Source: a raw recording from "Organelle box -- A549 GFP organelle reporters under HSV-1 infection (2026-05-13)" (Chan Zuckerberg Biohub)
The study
Live human lung adenocarcinoma cells (A549), each well carrying one GFP-tagged organelle marker, were left uninfected or given mCherry-tagged herpes simplex virus 1 (HSV-1) at MOI 3 and imaged by spinning-disk confocal. The collection allows organelles to be compared with and without virus.

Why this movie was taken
It is one of 16 fields of the infected RAB11A well; uninfected fields come from well D5. Nobody chose it for what it shows, and it may be uneventful. Four panels show one field: top left, GFP-RAB11A (recycling endosomes), maximum projection that may not span the cells' whole depth; top right, label-free phase, one plane; bottom left, the virus's mCherry, which fills infected cells, one plane; bottom right, Hoechst (DNA), one plane. Eight frames, at 0, 3, 6, 9, 12, 15, 18 and 21 h after virus was added; 0.352 µm per pixel. Cells can move, divide or detach unseen between frames. Contrast is fixed, with gamma 0.7 on fluorescence; the brightest parts can saturate. Bleaching, drift and focus are uncorrected. Fields of one well may overlap and are not independent replicates.

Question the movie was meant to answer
Do the RAB11A signal, cell shape, nuclei and viral mCherry change over 21 h after virus is added, and if so, when and in which cells?

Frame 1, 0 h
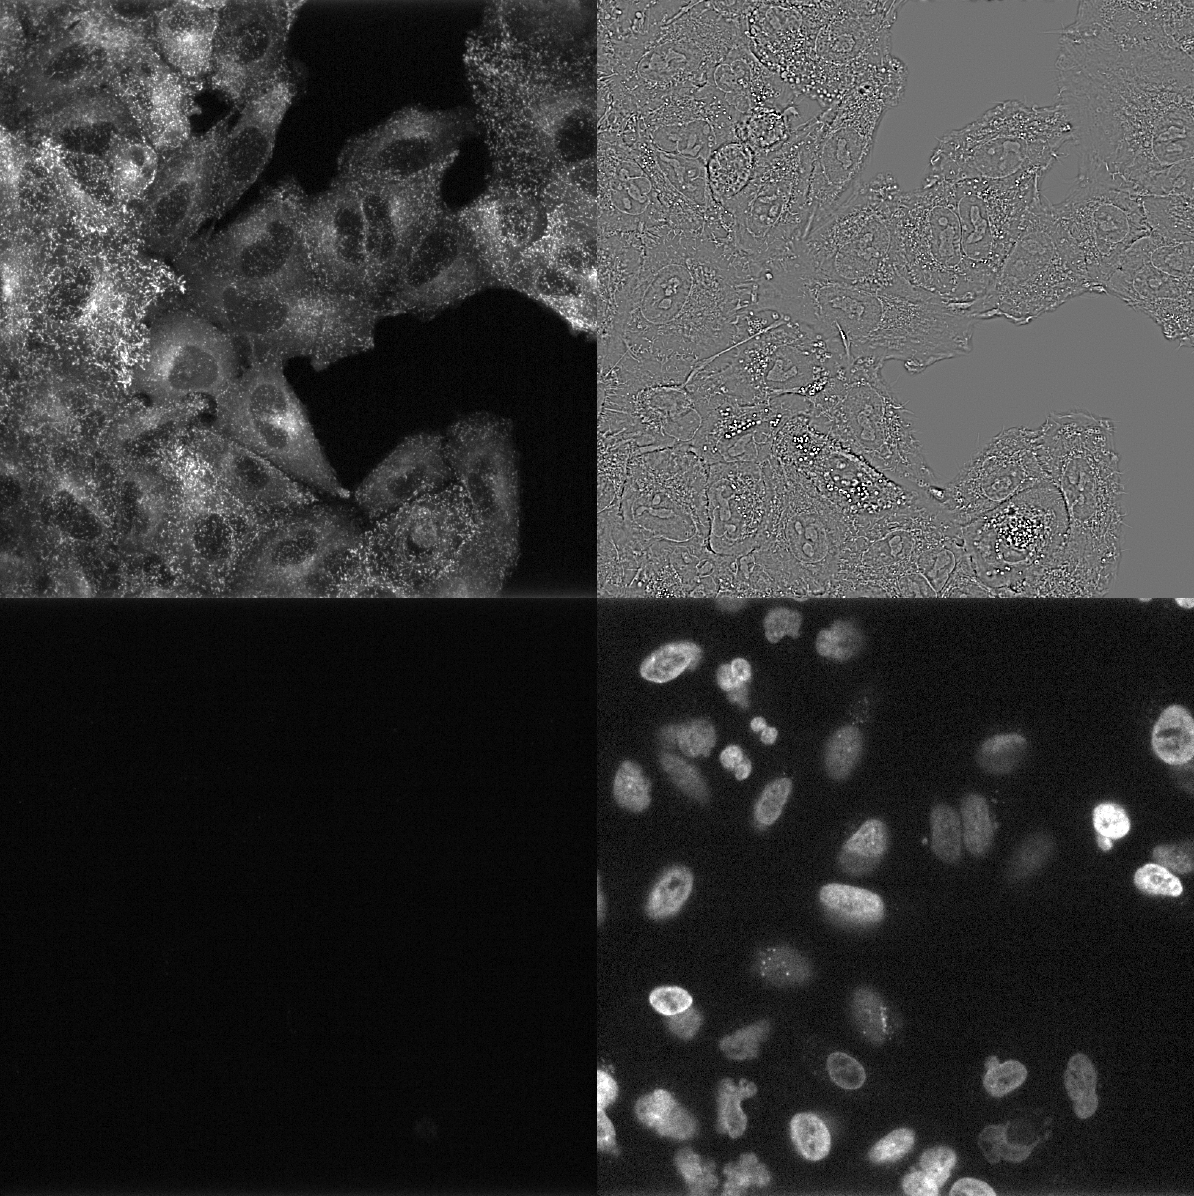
These A549 cells are lung epithelial cells whose recycling endosomes carry GFP-RAB11A, a small GTPase that normally helps return internalised receptors and membrane to the cell surface, largely along microtubules. HSV-1 delivers its genome to the nucleus, where viral genes are transcribed and DNA is replicated. Newly made particles then acquire their envelope from cytoplasmic membranes, and other work places Rab11a on carriers that take viral tegument and glycoproteins to exit sites (PMC4584305), so this compartment could plausibly be redirected. The mCherry reports when an infected cell makes viral protein.

At 0 h the system is essentially at its pre-expression baseline. The cells form a spread, adherent sheet with open gaps and thin lamellar edges, and most nuclei are oval with clear nucleoli in phase. RAB11A endosomes are scattered as puncta through the cytoplasm, with a juxtanuclear concentration in some cells; marker level and pattern already vary widely between neighbours. Viral mCherry is absent, apart from a barely detectable glow over one heavily granular, vacuolated cell, too early for viral expression and probably autofluorescence.

Two adjoining rounded, granular cells contain clustered, compact DNA bodies. They could be dying, or could be leaving an irregular division and not yet respread. Several other nuclei are lobed, as many are in uninfected fields of this line. These features predate any viral effect and should not be credited to infection later.

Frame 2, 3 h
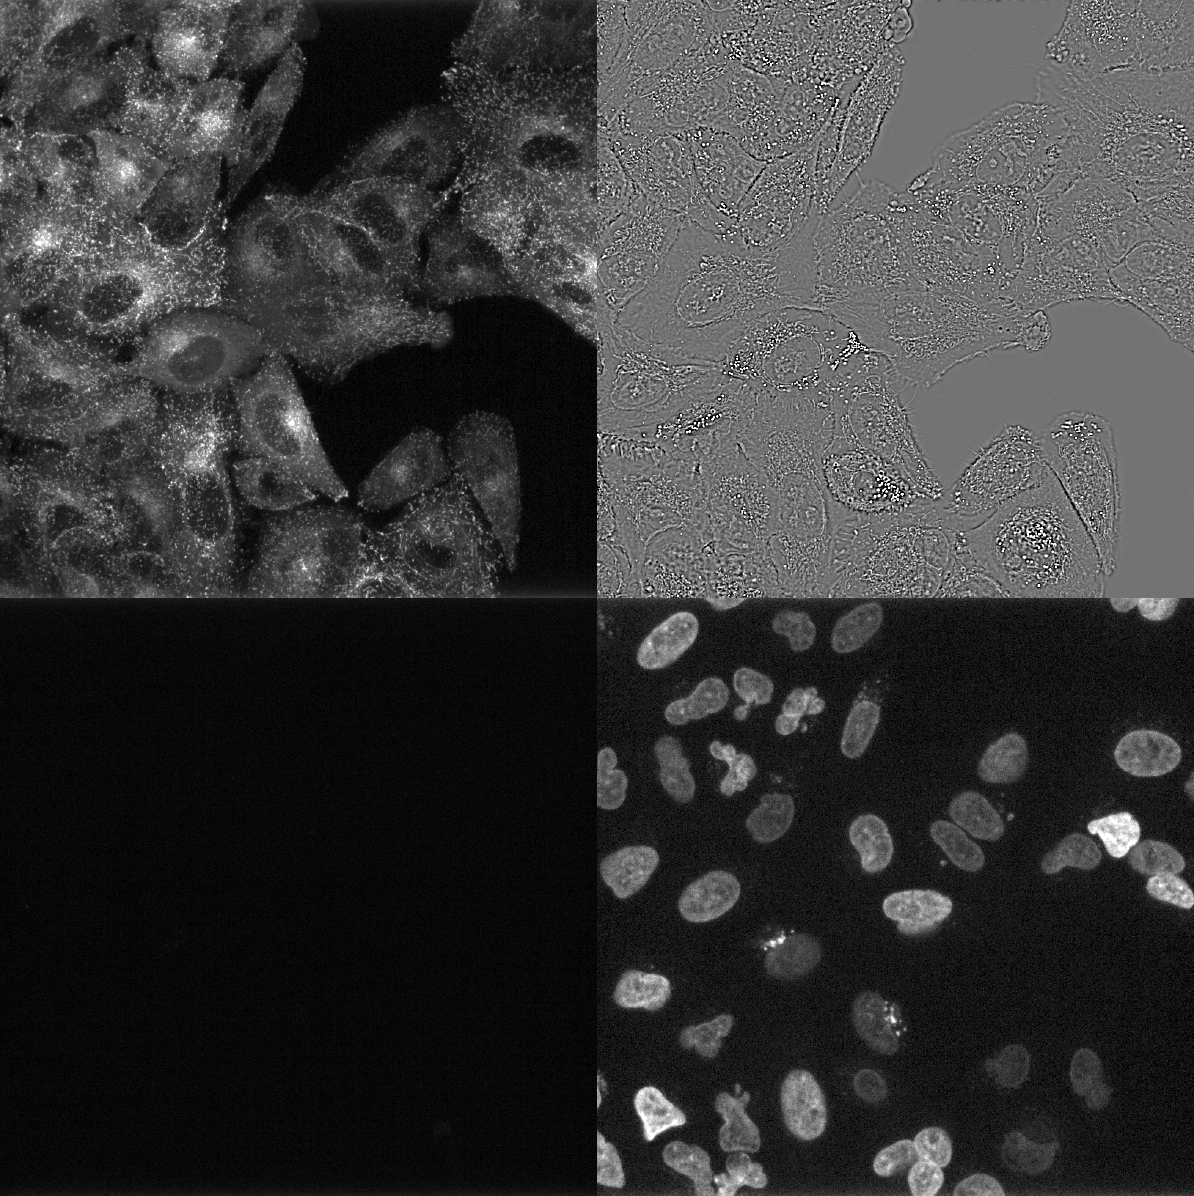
By 3 h these cells are still moving and reshaping, but viral protein remains below detection: no cell has gained mCherry. HSV-1 can already have reached nuclei and begun early transcription by now, with the reporter lagging through translation and maturation, so this dark panel does not mean uninfected cells.

RAB11A endosomes look less peripheral in the crowded region, where several cells now hold a compact juxtanuclear cluster, a pattern expected when recycling membranes gather near the microtubule-organising centre. Cell movement makes matching uncertain, and nothing ties this to virus. Some edge cells have narrowed and pulled apart, while another extends a lamella into the gap. The sheet as a whole spreads slightly, from about 82 to 84% of the field, as uninfected sheets also do in this interval, so ordinary motility explains both.

The two rounded cells are gone, and spread cells with multilobed nuclei occupy that area, which fits respreading after an irregular division better than death. Two dim nuclei have brighter Hoechst puncta beside them, perhaps dye in lysosomes; uninfected cells show the same. Sharper nuclear outlines probably reflect focus.

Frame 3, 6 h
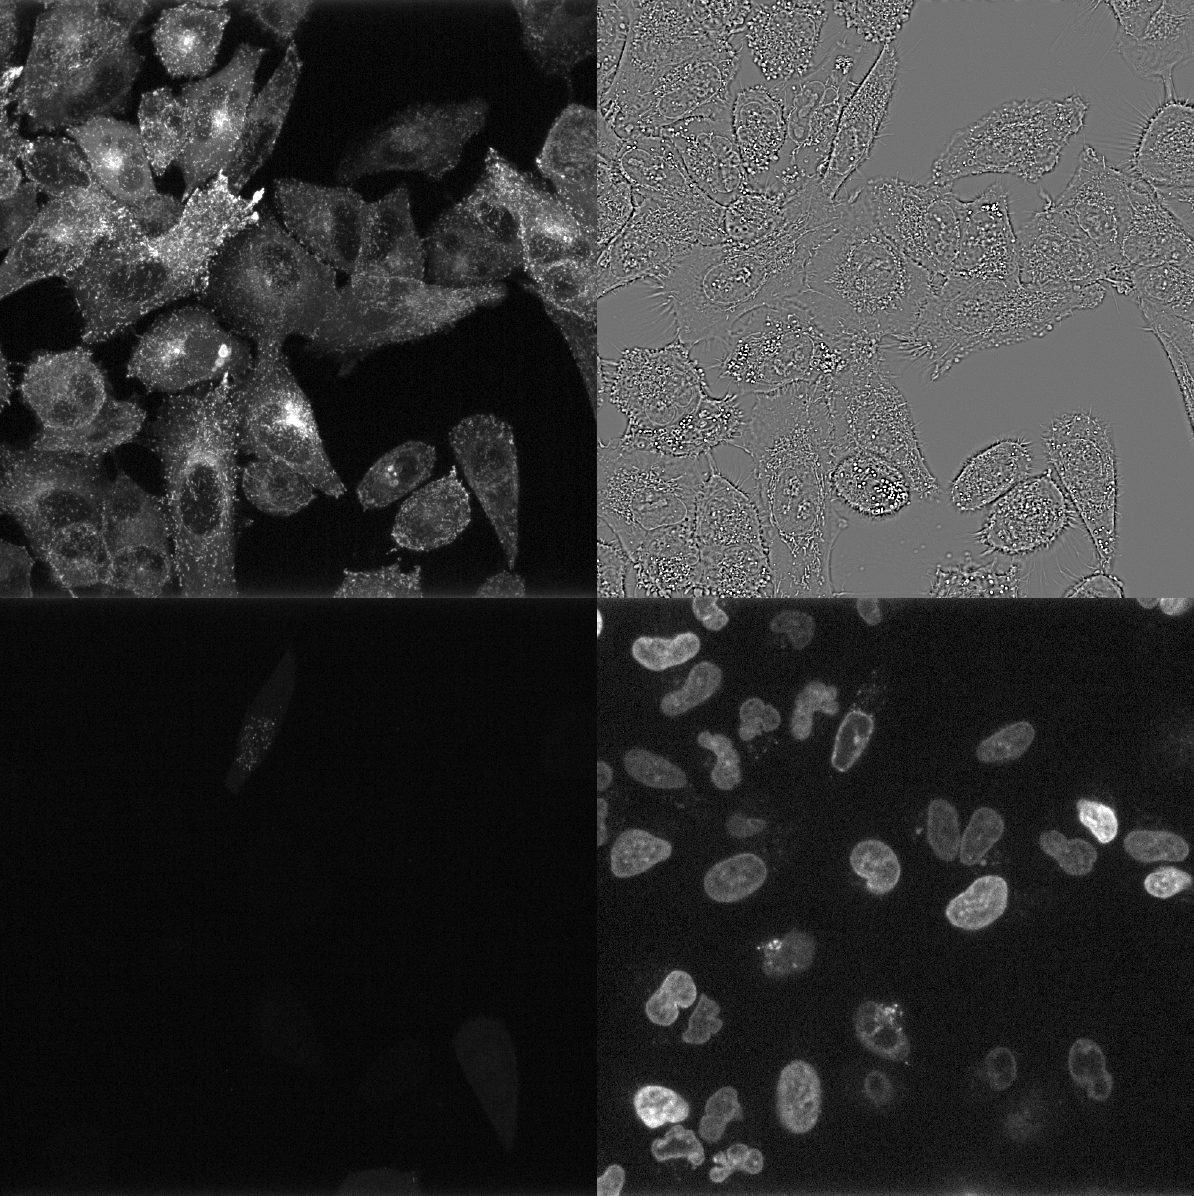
Viral protein becomes detectable between 3 and 6 h, in only a few cells. The spindle-shaped cell at the gap edge, the wedge-shaped cell and one at the lower border lead with similar faint mCherry through the cell; the spindle cell is set apart by bright puncta over its nucleus. Hoechst already forms a rim around a darker interior in both the spindle and wedge cells. HSV-1 replication compartments are known to merge and push host chromatin outward (PMC6832731), so these cells have probably begun viral DNA replication. A few other cells are barely above background, consistent with asynchronous infection.

Many cells are also withdrawing their margins: the sheet falls from about 84 to 78% of the field, begins to break into islands, and leaves fine retraction fibres at former attachments. Uninfected sheets keep spreading over the same hours, so general culture or imaging stress explains this poorly. Rounding and broken contacts are familiar HSV-1 effects (PMC10317221), and mCherry-negative cells retract too, probably because infection precedes detectable reporter, although a difference between wells is not excluded.

RAB11A membranes crowd into some retracting tips, and two cells gain enlarged, bright bodies, perhaps swollen or fused endosomes. One has only a trace of mCherry and the other none, and other cells keep ordinary puncta, so a viral cause is unproven.

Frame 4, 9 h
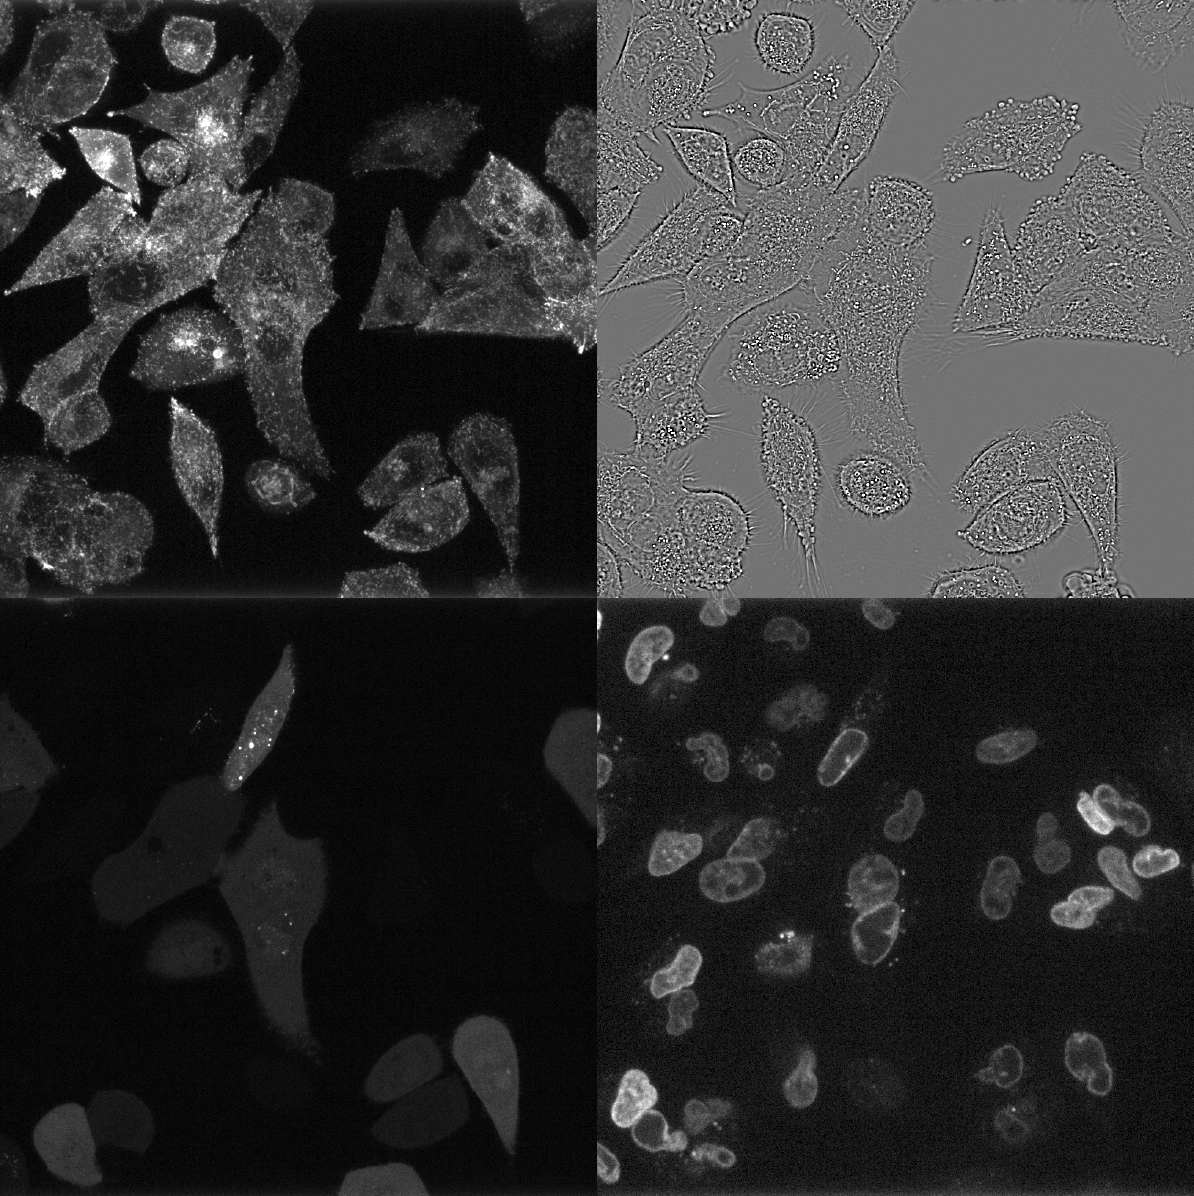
Viral protein synthesis has now spread to roughly a dozen cells, still out of step. The 6 h leaders, the spindle and wedge cells, are brighter, and the spindle cell's nuclear puncta have become fewer, larger foci, perhaps sites of viral assembly or replication. Hoechst outlines smooth rims around darker interiors in the wedge cell, its oval neighbour and the central elongated cell, as expected if replication compartments are displacing chromatin. The central cell now holds two nuclei in one even field of mCherry. At 6 h this place held two cells, a lower one with a bright RAB11A cluster and clear mCherry and an upper one with almost none, and phase now shows no border between them. Fusion is therefore the likeliest reading, although a 3 h gap leaves overlap possible.

RAB11A membranes in that shared cytoplasm have lost the bright juxtanuclear cluster and become fine, scattered puncta, while upper cells with little or no mCherry keep theirs. The granular cell beside it keeps its cluster and swollen bodies despite new mCherry, so dispersal is not uniform. Both cells with enlarged bodies at 6 h are now positive, making a viral link more plausible.

Retraction continues, to about 71% of the field, while uninfected sheets still spread. A dark cell has narrowed to a spindle, so mCherry level alone does not predict shape change.

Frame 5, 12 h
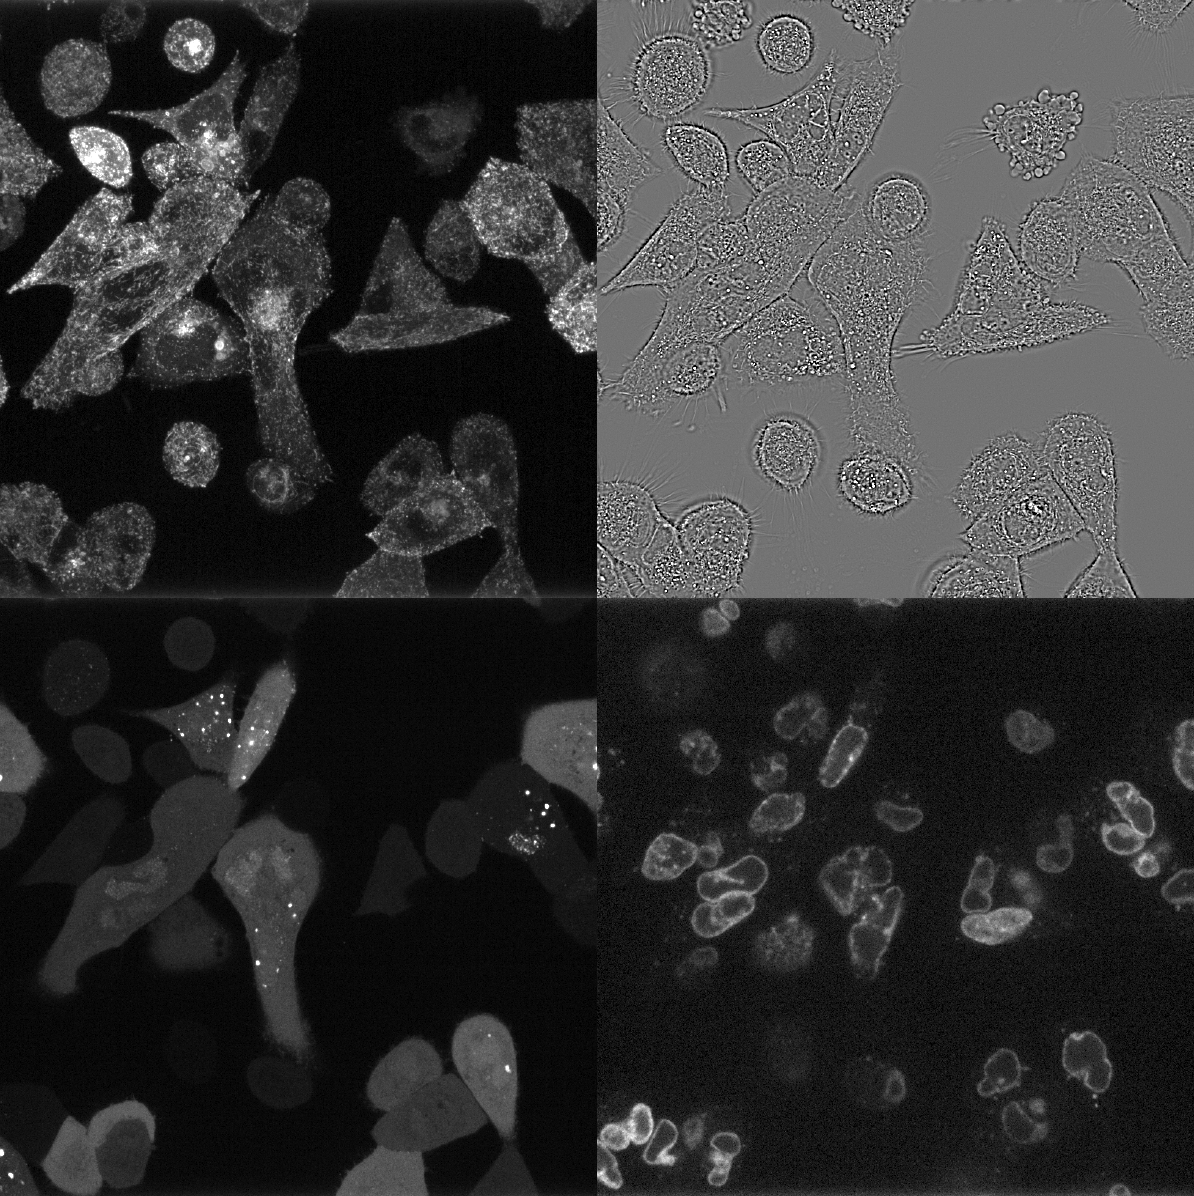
Viral protein production has become nearly field-wide between 9 and 12 h: about 25 of 29 measured nuclei now carry mCherry, at very different levels. In the central and neighbouring elongated cells, mCherry concentrates in irregular patches inside nuclei whose Hoechst is pushed into rims and strands, which fits viral proteins accumulating in enlarging replication compartments. Other cells fill with bright puncta, possibly assembly sites or aggregates. The elongated cell's mCherry now extends into the cell below it, which was dark at 9 h and kept its own nucleus. That territory has jumped from background to the elongated cell's own level, and two rimmed nuclei lie together in the shared cytoplasm. This favours fusion, while a small round cell resting against it stays dark.

RAB11A membranes contradict a simple dispersal story: the strongly infected central cell has gathered a juxtanuclear cluster again, so the 9 h loss was not lasting there. The elongated cell instead holds fine linear arrays, perhaps tubules or vesicles along microtubules. A dimly infected round cell near the top holds an intense compact body.

Several cells round up, including the dim spindle cell below; its denser RAB11A may partly reflect thickness. The sheet shrinks further, to about 66% of the field. One mCherry-negative cell shrinks and blebs heavily; it may be dying, but one frame of blebbing does not establish death.

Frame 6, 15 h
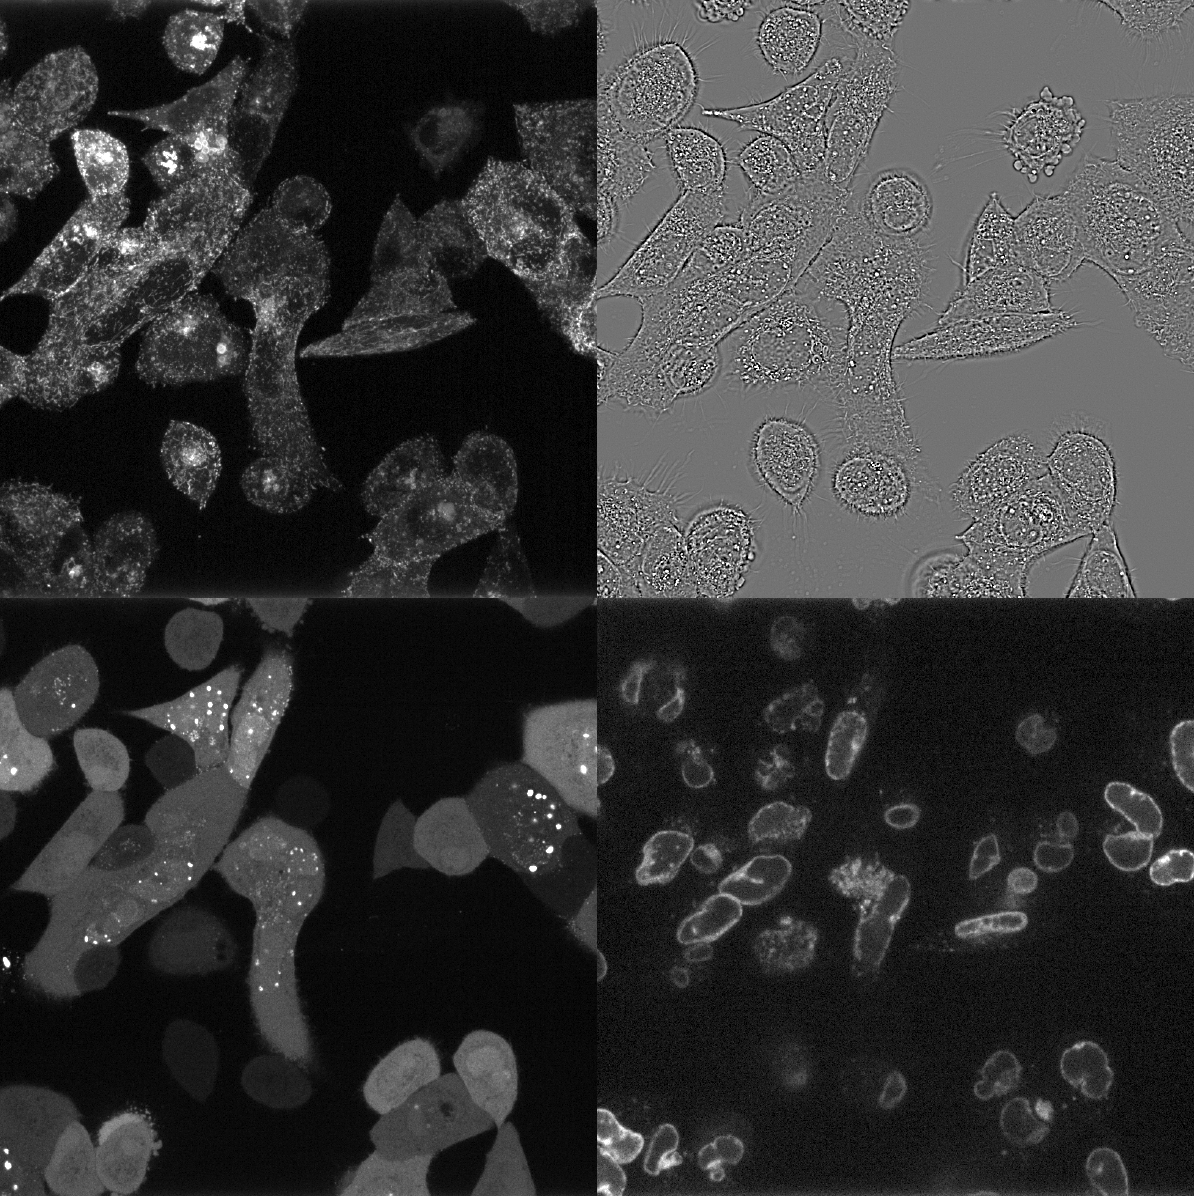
Infection is moving into a later phase in the strongest cells. In the elongated and central cells, the irregular intranuclear mCherry patches fade into a more even signal while compact bright bodies multiply. The two cells differ in where these form: in the elongated cell most lie inside the nuclei, many against the Hoechst rim, whereas in the central cell many are cytoplasmic. Maturing replication or capsid-assembly sites could explain the former, and export and assembly the latter, though aggregates or degradative compartments are possible for both. One central-cell nucleus loses its rim for clumped Hoechst, either chromatin collapse or a changed focal plane. Late starters catch up, including the almond-shaped cell and its neighbour below. That neighbour approaches the elongated cell's level, but a border remains between them, so it has not clearly joined; sharply bounded dim cells beside it have not mixed either.

RAB11A again shows no single fate: the central cell's cluster weakens, whereas a small, dimly infected round cell gains intense bodies.

The 12 h rounding was partly reversible, since some rounded cells respread or regrow tails, and the sheet stops shrinking. The mCherry-negative blebbing cell persists, so its death remains unproven, while a strongly infected lower cell starts blebbing.

